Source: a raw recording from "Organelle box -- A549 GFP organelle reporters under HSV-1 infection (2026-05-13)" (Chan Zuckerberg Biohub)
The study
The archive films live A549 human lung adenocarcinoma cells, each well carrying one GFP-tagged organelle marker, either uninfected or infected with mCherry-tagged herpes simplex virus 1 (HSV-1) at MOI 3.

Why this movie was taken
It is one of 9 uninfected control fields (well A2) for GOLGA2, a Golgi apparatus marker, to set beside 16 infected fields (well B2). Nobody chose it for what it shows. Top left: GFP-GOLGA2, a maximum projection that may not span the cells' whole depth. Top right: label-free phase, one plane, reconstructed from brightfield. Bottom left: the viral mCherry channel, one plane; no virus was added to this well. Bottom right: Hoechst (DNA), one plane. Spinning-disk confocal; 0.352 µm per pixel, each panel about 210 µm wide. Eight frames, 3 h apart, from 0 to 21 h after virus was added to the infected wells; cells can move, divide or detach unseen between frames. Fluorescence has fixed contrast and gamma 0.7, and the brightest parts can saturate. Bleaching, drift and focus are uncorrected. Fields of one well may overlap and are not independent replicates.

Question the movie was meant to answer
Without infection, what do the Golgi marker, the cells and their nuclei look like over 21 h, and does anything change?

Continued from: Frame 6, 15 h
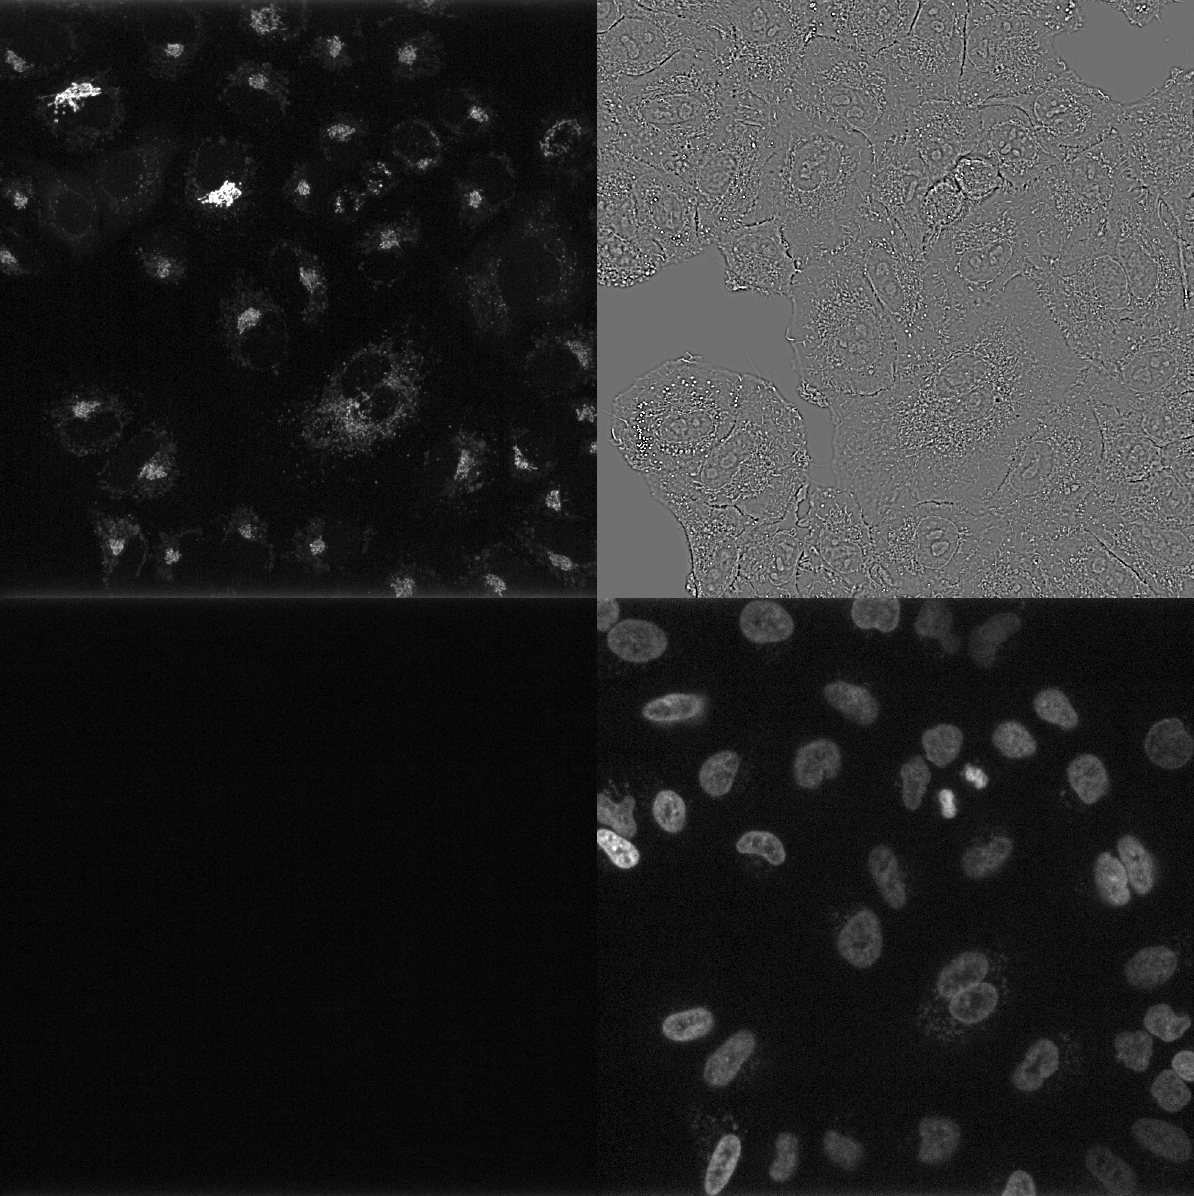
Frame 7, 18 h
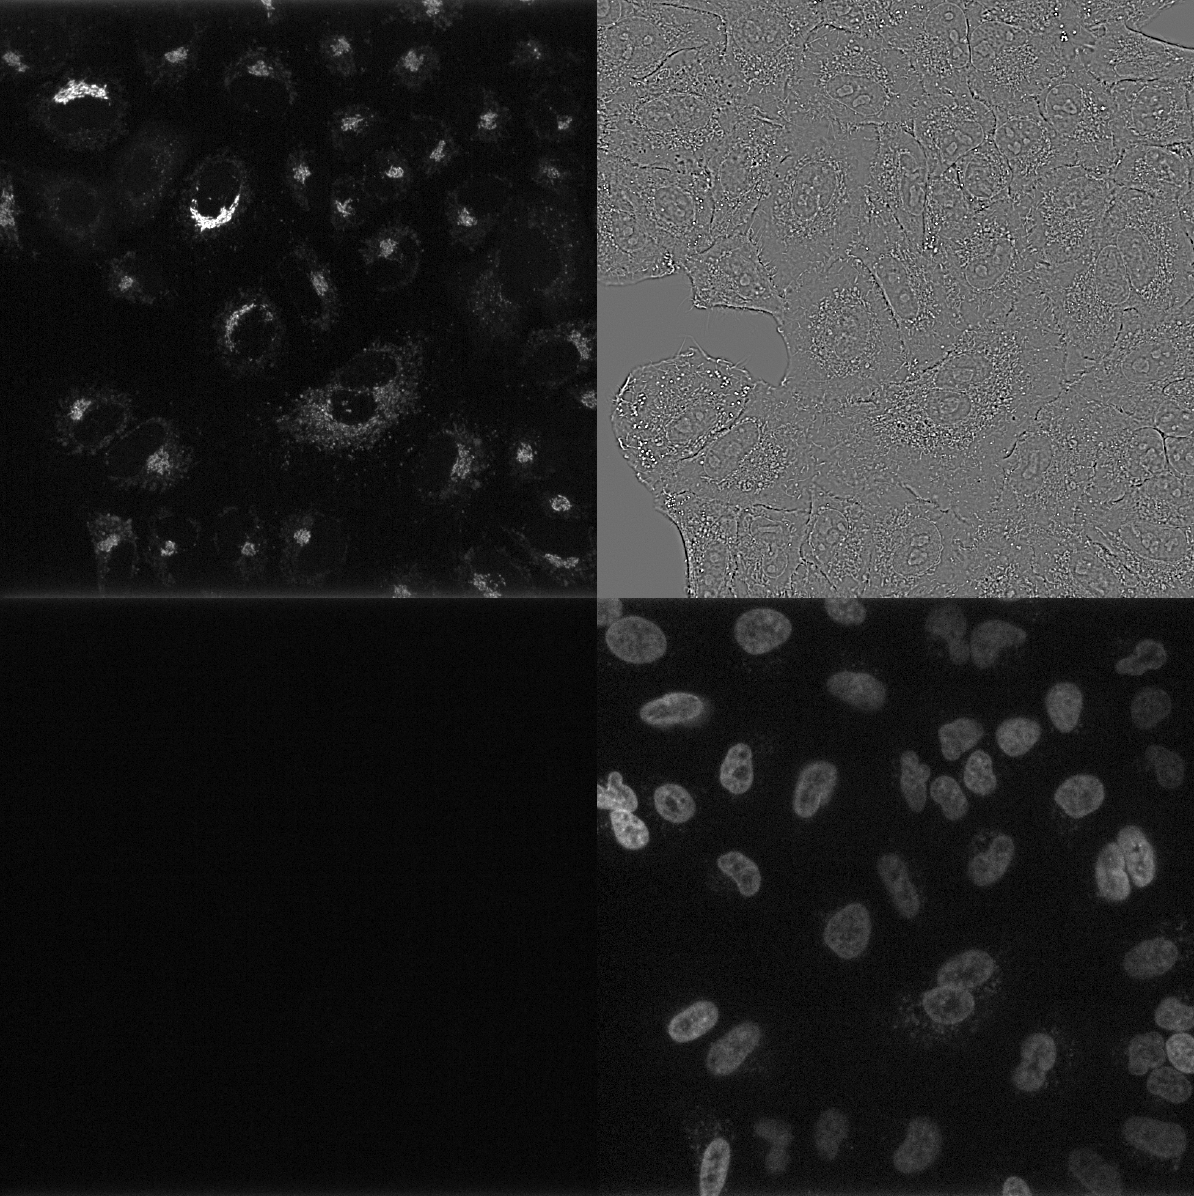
The dividing pair has returned to interphase, and its Golgi rebuilding has finished. The two condensed telophase chromatin masses near the island's centre are now larger, decondensed nuclei in reflattened cells, and the coarse GOLGA2 clumps of each daughter have become one juxtanuclear cluster. This matches the recovery after the 9 h anaphase and supports continued fusion and inward gathering of inherited Golgi.

At the right edge, the cell whose Golgi encircled its large round nucleus has probably divided too: two smaller nuclei, each with a cluster, occupy its place. No nucleus in the field now looks clearly mitotic.

Interphase Golgi also keeps changing shape. The brightest mass has opened into a crescent beneath its nucleus, and the compact Golgi of a cell near the open substrate now curves around its nucleus. The binucleate cell keeps its dispersed network.

Cells are spreading into both gaps, broadening the island's contact with the formerly isolated pair. The viral channel remains blank.

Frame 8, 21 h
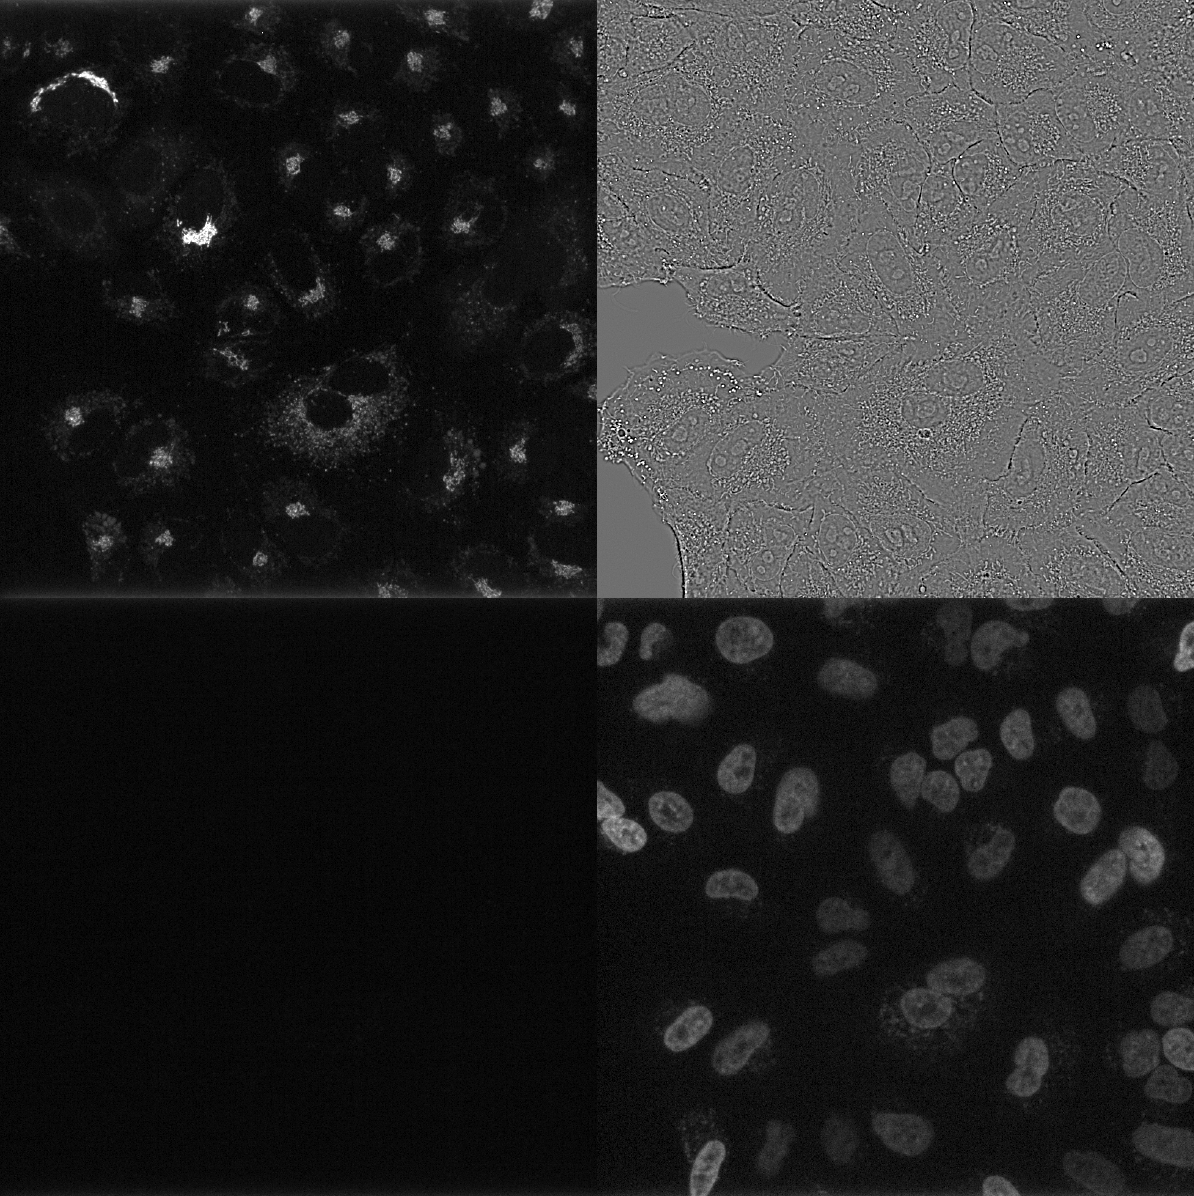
The uninfected cells are still dividing and rebuilding compact Golgi at 21 h. Beside the gap, the large round nucleus whose Golgi curved around it at 18 h has been replaced by two smaller interphase nuclei in reflattened cells. Mitosis itself passed unseen. The upper daughter's GOLGA2 is already one cluster, while the lower's is looser and small pieces lie between them, so gathering is probably still finishing and need not be synchronous in sisters.

A second cell, in the upper-left corner, has probably divided in the same interval. Two small, bean-shaped nuclei facing each other replace its nucleus of about 300 µm², and its single Golgi cluster has become several small, loose clumps. These daughters too seem to be still gathering their Golgi.

Interphase Golgi again reshapes in both directions. One of the two brightest ribbons stretches into a thin arc over its nucleus, which now looks larger and irregular though blurred; the other contracts from a crescent into a dense mass. The binucleate cell's network persists around both nuclei.

Cells have closed the upper-right gap and narrowed the left one by spreading and migrating. Across 21 h, Golgi dispersal has been transient in mitosis or stable in the binucleate cell, with no progressive, culture-wide fragmentation and a blank viral channel.

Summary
In interphase, A549 cells generally keep GOLGA2-marked Golgi beside the nucleus, a position known to depend on microtubules and dynein. At mitosis they disperse it, and the daughters gather it again. A probable mitosis at 0 h gave two daughters with compact Golgi by 3 h. An anaphase cell at 9 h held only scattered puncta, but its daughters had clusters by 12 h. A telophase pair at 15 h held coarse clumps, which became single clusters by 18 h, and two new pairs were probably still gathering Golgi at 21 h. Dephosphorylation of Golgi proteins and vesicle fusion probably drive this recovery, but neither is visible here.

Between divisions, the brightest ribbons repeatedly contracted and extended around their nuclei. One large, apparently binucleate cell kept a dispersed network throughout. Nuclei rose from about 30 to nearly 50, through about a dozen seen or inferred divisions and probably some migration into the field. Open substrate fell from about a third of the field to about a twentieth, as cells closed the upper-right gap and narrowed the left one.

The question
Without infection, most cells keep compact or curved juxtanuclear Golgi and oval to lobed interphase nuclei. The cells stay flat and attached apart from rounding at mitosis, and no death was evident. Change does occur: the culture becomes denser, Golgi shape fluctuates, and dividing cells disperse and rebuild Golgi. There is no progressive, culture-wide fragmentation, and the viral channel stays blank apart from one speck of debris at 3 h.

The movie answers this clearly for this field: 0, 12 and 21 h show the maintained pattern, and 9, 15 and 18 h show the division cycle. It answers only partly for the condition, because this is one field, 3 h gaps hide most mitoses, and focus and bleaching limit intensity comparisons. It cannot show what HSV-1 does.

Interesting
1. Some of the Golgi fluctuation may be the cell cycle. Three cells with GOLGA2 spread around a large nucleus (about 240 to 290 µm²), at 12, 15 and 18 h, were each replaced by two smaller nuclei one frame later. In RPE1 cells the ribbon spreads in S phase and encircles the nucleus in G2 (PMC7290758). The sequence is fairly clear, the phase is a guess, and spreading does not always predict division: one bright ribbon wrapped its nucleus at 3 h and drew back, and the 15 h telophase cell had a compact Golgi at 12 h. Film faster with a cell-cycle reporter.

2. The apparently binucleate cell keeps dispersed Golgi for 21 h without dividing. Extra or separated centrosomes, or altered microtubules, could prevent one ribbon forming. Persistence is clear; the cause and a link to binucleation are guesses. Stain γ-tubulin, microtubules and membranes in many binucleate cells, and induce binucleation by blocking cytokinesis.

3. Hoechst-positive cytoplasmic puncta build up around the binucleate nuclei: almost none at 3 h, faint at 6 h, plain by 9 to 12 h, then steady, with others appearing in more cells later. Another uninfected field also shows them by 21 h. They could be dye in lysosomes, mitochondrial DNA or other cytoplasmic DNA. Their presence is fairly certain, their identity is not. Test with LysoTracker, anti-DNA and TFAM staining, and with reduced dye or light.

4. Two broad cells have hazy GOLGA2 without a cluster: one near the left edge, whose probable daughters keep the haze through 21 h, and an apparently binucleate one at the right that never divides. Their cytoplasmic signal is no lower than in other cells, so weak expression alone does not explain it; reporter not held on Golgi, or autofluorescence in cells lacking the tag, could. I am moderately sure of the lineage. Stain endogenous GM130 and another Golgi protein, and compare with untagged cells.

